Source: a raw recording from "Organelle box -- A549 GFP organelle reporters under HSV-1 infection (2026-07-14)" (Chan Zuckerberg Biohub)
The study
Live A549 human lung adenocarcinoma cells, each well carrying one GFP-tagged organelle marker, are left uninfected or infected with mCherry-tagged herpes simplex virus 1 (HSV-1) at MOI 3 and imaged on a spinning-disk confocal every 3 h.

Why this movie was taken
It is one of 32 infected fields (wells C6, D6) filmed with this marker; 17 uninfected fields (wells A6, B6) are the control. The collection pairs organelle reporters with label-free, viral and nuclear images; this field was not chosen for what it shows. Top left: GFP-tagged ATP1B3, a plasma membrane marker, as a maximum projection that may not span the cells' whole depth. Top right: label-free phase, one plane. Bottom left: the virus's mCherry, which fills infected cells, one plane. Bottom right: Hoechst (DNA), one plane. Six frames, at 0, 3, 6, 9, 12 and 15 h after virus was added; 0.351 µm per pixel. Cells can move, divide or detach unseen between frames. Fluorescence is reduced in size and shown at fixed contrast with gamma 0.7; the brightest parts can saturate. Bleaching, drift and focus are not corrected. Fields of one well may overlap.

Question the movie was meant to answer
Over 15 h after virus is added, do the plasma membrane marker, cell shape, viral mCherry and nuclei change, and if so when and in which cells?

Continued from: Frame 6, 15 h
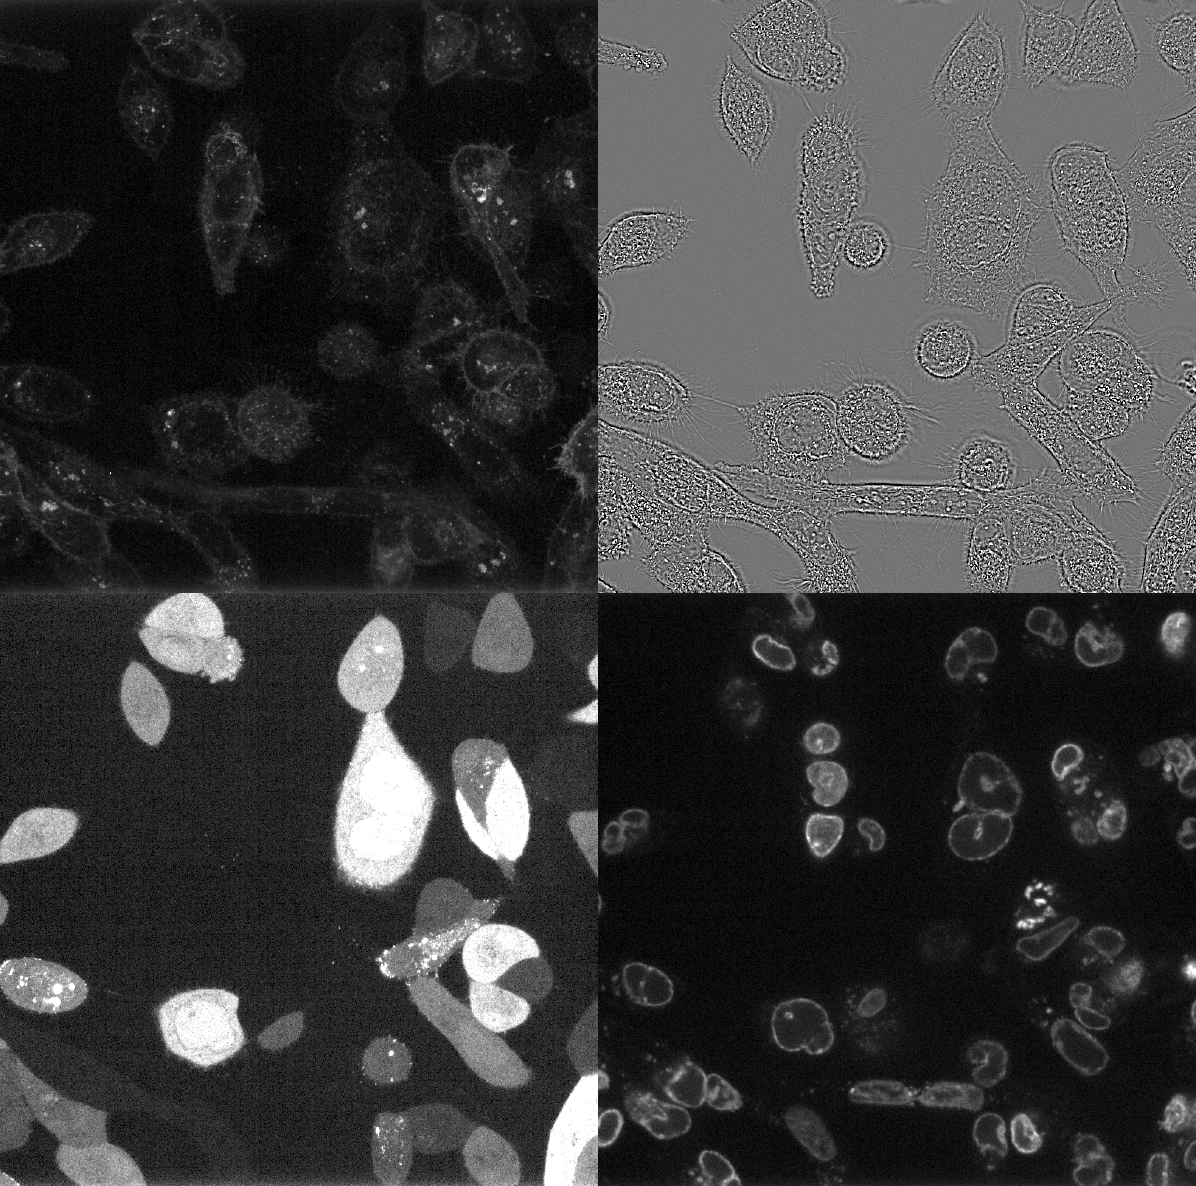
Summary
ATP1B3, the Na⁺/K⁺-ATPase β3 subunit, marks the cell surface and some internal vesicles. From other work, HSV-1 copies its DNA in the nucleus, pushes host chromatin outward, swells the nucleus (PMC6832731) and depletes many host proteins, most extensively late (PMC7539533).

At 0 h the cells formed a mostly flat sheet beside a gap. By 3 h cells at the gap had narrowed, leaving probable retraction fibres, with mCherry still at background. Viral expression became detectable by 6 h, strongest in one spread cell, and reached more cells by 9 h and most by 12–15 h. That spread cell is binucleate and probably arose by fusion of two neighbours between 3 and 6 h; elsewhere sharp mCherry borders argue against open fusion. In the spread and tethered cells, nuclei grew about 1.7-fold in area, chromatin formed a thin rim and mCherry concentrated over the nuclei by 15 h, probably reflecting viral replication compartments.

Retraction and rounding continued in expressing and non-expressing cells, and cell-free area rose from about 22% to 36%. ATP1B3 kept outlining many cells but dimmed steadily to about a fifth of its starting level within cells, while internal clusters became more prominent by 12–15 h.

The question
The movie answers much of it with the uninfected fields beside it. Viral expression is clear: none at 0 and 3 h, a few cells at 6 h, then asynchronous spread from 9 to 15 h. Nuclear change is fairly clear in strong expressers (9–15 h), but rimmed nuclei also occur in weak expressers, and focus affects a single plane.

The sheet opens from 6 h, in mCherry-negative cells too. Two uninfected fields, one from each control well, instead close their gaps and gain nuclei, while further infected fields from both wells also retract. Shape loss therefore goes with infection of the well, though not with each cell's visible expression. ATP1B3 keeps roughly two thirds to four fifths of its level in those uninfected fields at 15 h but falls to about a fifth here and in two other infected fields. Bleaching alone is therefore unlikely; viral shutoff, surface removal and changed cell height remain possible.

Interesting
1. Shape and viral expression come apart. The strongest early expresser stays spread through 15 h, perhaps because it is a syncytium, while the mCherry-negative column retracts with nuclei still filled. Neighbours' pull, secreted signals or undetected infection may act on the column. I am confident of the mismatch, not the cause. Test: compare UV-inactivated virus, staining for ICP4 and focal adhesions.

2. The brightest cell at 6 h holds two nuclei that lay in separate cells at 3 h, and another infected field shows a larger multinucleate area evenly filled with mCherry. Fusion could pool viral genomes and products, giving the early lead, or early expression could cause the fusion. Confidence in fusion is fairly high, in the order low. Test: mix cells with two cytoplasmic dyes and image every few minutes.

3. ATP1B3 leaves the overall signal while coarse internal clusters stand out at 12–15 h, as in the tethered cell. Such clusters are scarce in uninfected fields, but surface dimming also makes them easier to see. Surface protein may be endocytosed, or new protein retained. Confidence is moderate that this goes with infection, low for the route. Test: surface-label ATP1B3 and co-stain endosomes, lysosomes and Golgi.

